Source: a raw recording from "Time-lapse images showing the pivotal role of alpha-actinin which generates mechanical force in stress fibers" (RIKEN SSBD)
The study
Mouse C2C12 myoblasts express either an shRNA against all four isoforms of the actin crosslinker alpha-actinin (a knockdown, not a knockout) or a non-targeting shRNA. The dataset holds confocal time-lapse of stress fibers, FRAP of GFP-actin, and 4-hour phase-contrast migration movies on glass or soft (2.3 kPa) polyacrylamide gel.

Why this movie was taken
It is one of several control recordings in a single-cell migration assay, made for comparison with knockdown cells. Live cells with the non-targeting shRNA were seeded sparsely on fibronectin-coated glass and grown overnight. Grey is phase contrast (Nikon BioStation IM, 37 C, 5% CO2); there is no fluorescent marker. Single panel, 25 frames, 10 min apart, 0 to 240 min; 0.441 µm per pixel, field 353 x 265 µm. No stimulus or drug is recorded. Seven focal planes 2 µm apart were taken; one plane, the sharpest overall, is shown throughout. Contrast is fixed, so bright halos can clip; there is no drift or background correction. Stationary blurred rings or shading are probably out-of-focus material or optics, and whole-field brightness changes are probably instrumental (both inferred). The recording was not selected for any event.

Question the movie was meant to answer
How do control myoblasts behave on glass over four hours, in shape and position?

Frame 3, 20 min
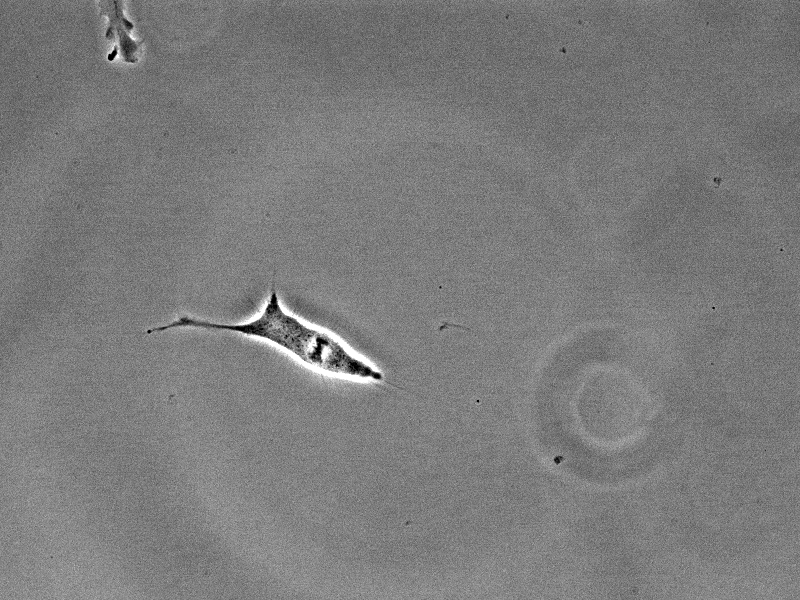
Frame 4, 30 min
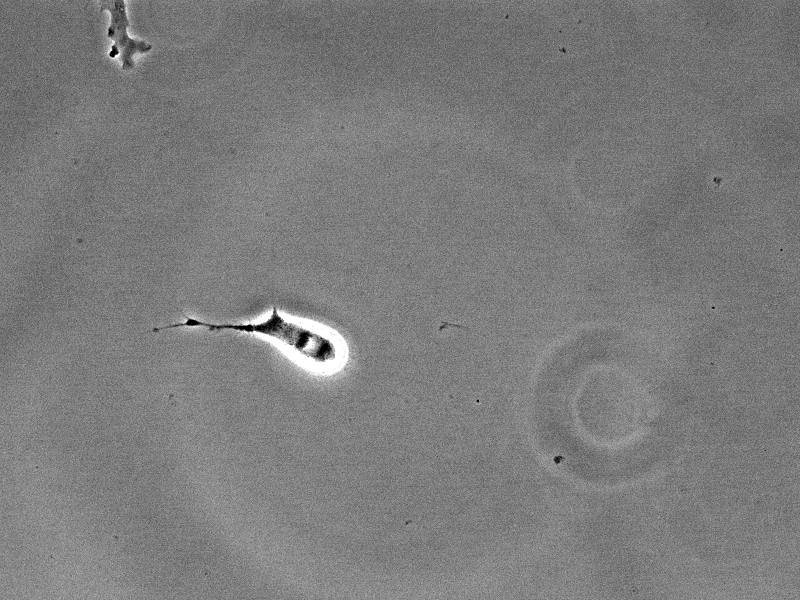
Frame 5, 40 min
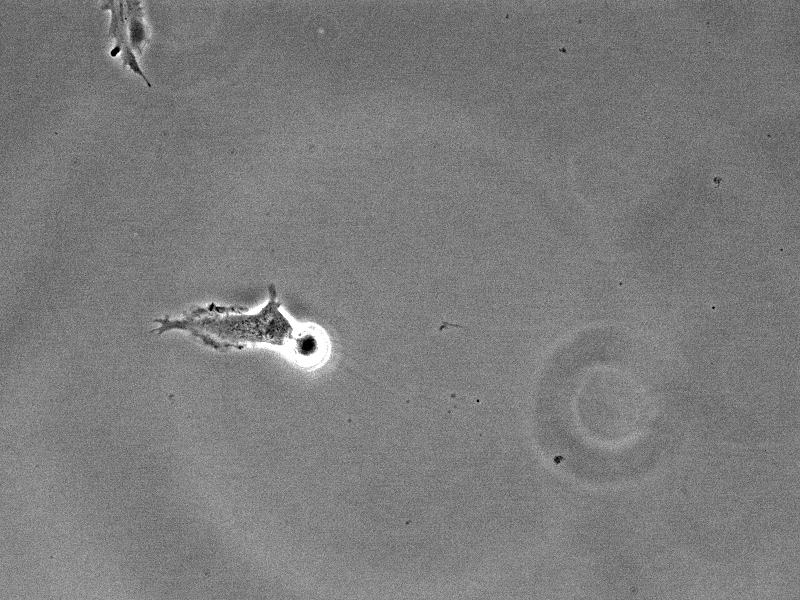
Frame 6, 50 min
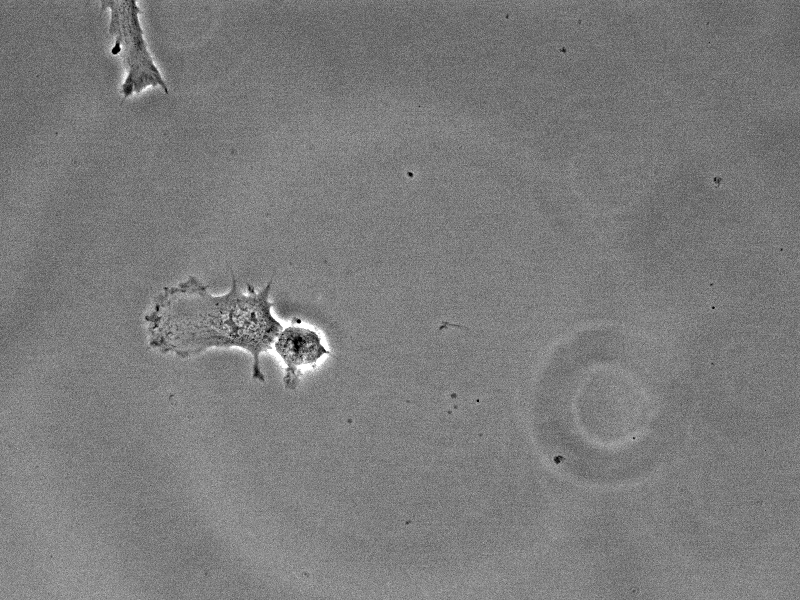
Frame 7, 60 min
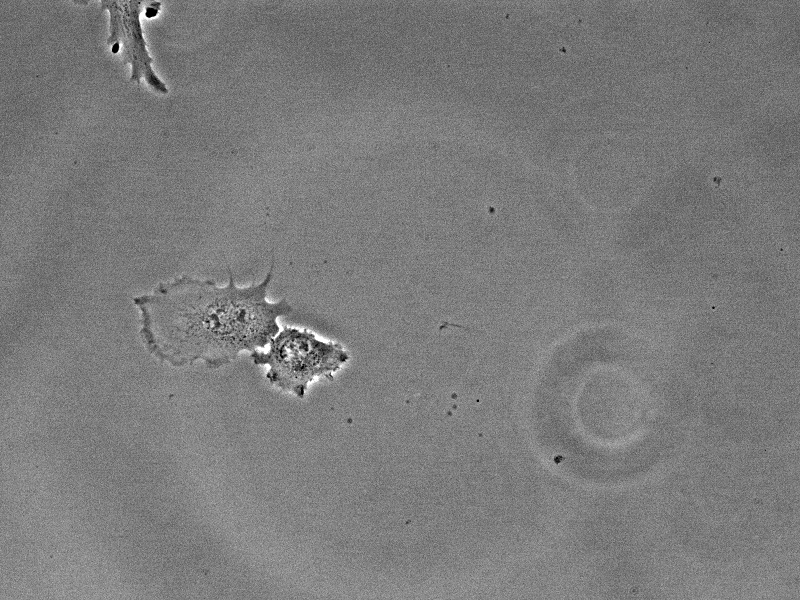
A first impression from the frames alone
The daughter that inherits the still-attached tail respreads first and gets a ready-made front. Frames: the mother never rounds fully. She keeps a thin beaded tail through metaphase and anaphase (20-30 min) while her other end becomes a dome. At 40 min the tail-side daughter is already a flat sheet with ruffle-like margins along the tail strand, while her sister is a haloed ball. By 50-60 min the strand is inside a broad fan facing away from the sister, who catches up by about 70 min. Known: retraction fibers can preserve a memory of the mother's shape (PMC7614879), and incompletely rounding cells can divide into unlike daughters (PMC7619237). Inference: adhesions that survive mitosis are handed to one daughter, so a mechanically asymmetric division gives siblings different start times and first polarity. One division cannot separate this from unequal daughter size or chance.

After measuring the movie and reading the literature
Daughter cell keeping the tail spreads first
In the one division filmed (1 of 1), a mouse muscle precursor cell stayed stuck to the glass by a long tail, and the daughter on the tail side, which also got most of the visible cell body, flattened roughly 10 to 20 minutes before her rounded sister; why is untested.

What could not be tested comes first: there is one division (1 of 1), no adhesion marker, no tail cut and no volume measurement, so the cause of the lead is open.

The C2C12 myoblast divides without rounding up completely. At 10 min she is spread, in prophase, with her nucleus nearer the right end. At 20 min she is spindle-shaped with a metaphase plate, still drawn out at both ends: a long tail on the left and a tapered point with a fine fiber on the right. The first reader missed this second attachment. By 30 min, in anaphase, the right end has pulled in to a dome while the left tail and a small spike remain. At 40 min the left daughter is already a flat sheet with ruffles on both sides of the tail; her sister is a bright ball.

Hand outlines give 914 versus about 242 µm2 at 40 min and 1501 versus 361 at 50 min. The ratio then falls from about 4 to 1.5 at 70 min and 1.3 at 120 min. Scaled to her own later size, the left daughter leads by roughly 10-20 min. The ball's area is uncertain because its halo is clipped, but no tested radius reverses the order. Each image is a single chosen focal plane, not a projection or average, so processing did not make the sequence, though it hides cell height.

The likely explanation is one-sided incomplete rounding: a daughter that leaves mitosis partly flat need not start from a sphere. This fits published work. Retraction fibers guide respreading and their loss makes it asymmetric (PMC7614879); elongated cells that do not round, with off-centre nuclei, divide into unequal daughters (PMC7619237).

Several measurements weigh against the stronger claim that inherited adhesions set timing and polarity. The tail side also received about 70% of the projected cell body, of which the thin tail is a small part. The dome may have had less contact with the glass. The sister kept a faint fiber too, and the sheet spread mostly beyond the mother's old outline. Both daughters spread apart, and the left one later grows arms roughly across the original axis, so a lasting 'ready-made front' is not shown.

Five other movies, three control and two knockdown, contain no division found by eye or by a bright-halo count that clearly picks out this one. The record does not discuss division; the probable source paper, PMC9958379, was not opened.

Verdict: a real, clear single example of a known kind of behaviour. The next step is to score many divisions with volume and adhesion markers, and to cut the tail before anaphase.

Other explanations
1. Unequal partition of cell body (about 22% as main cause; probably contributes): off-centre nucleus at prophase and about 70% of projected body on the tail side at metaphase and anaphase; 120-min area ratio still 1.3. Against as sole cause: the ratio falls from about 4 at 40-50 min to 1.3, so most of the early difference is timing. True volumes unknown.
2. Out-of-plane tilt, the right daughter sitting higher with less contact (about 10%): associated with asymmetric respreading in PMC7614879. For: bright halo and dome on the right. Against: both chromatid sets lie side by side and sharp in one plane at 30 min. One selected plane cannot exclude some tilt.
3. Chance difference between sisters (about 7%): cannot be excluded with one division; it does not predict that the side already flat at anaphase leads.
4. Imaging artefact (under 1%): sequential frames, stationary debris.

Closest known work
Nearest: PMC7614879 (opened): retraction fibers keep a memory of the mother's shape and guide respreading; shake-off, which removes fibers, makes control daughters respread asymmetrically; Ras severs fibers and gives asymmetric respreading (area ratio 2 or more). Same: attachment through mitosis bears on respreading symmetry; daughter area ratio measured. Differs: MCF10A; asymmetry tied to out-of-plane spindles; not an anchored daughter beside a detached one.
PMC7619237 (opened): elongated cells that fail to round ('isomorphic' division) give unequal-sized daughters, set by length and an off-centre nucleus at prophase. Same: long protrusion kept, off-centre nucleus, unequal partition. Differs: endothelial and neural progenitor cells; outcome is size and fate determinants, not respreading time, in the passages read.
PMC4872764 (opened): elongated divisions in 3D matrix, rare on 2D; cites Swiss 3T3 cells in fibrin keeping long attached protrusions. Differs: division axis is the readout.
PMC10104879, PMC9106588, PMC6122981, PMC4949487 (abstracts only): adhesion in mitosis; background.
Left as new: only a single side-by-side example, in a C2C12 cell on glass, of the tail-bearing sister spreading first.

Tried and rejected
Automatic texture segmentation merged halos and lost flat lamellae; replaced by hand outlines. Footprint re-occupation: rejected for the left daughter, only 27% of her area at 60-70 min lies in the 10-min footprint. 'The detached sister has no fibers': rejected, a faint fiber is visible. A high-gain view clipped the background and added little. Replication: no other division found. Durable ready-made front: not supported by later frames.

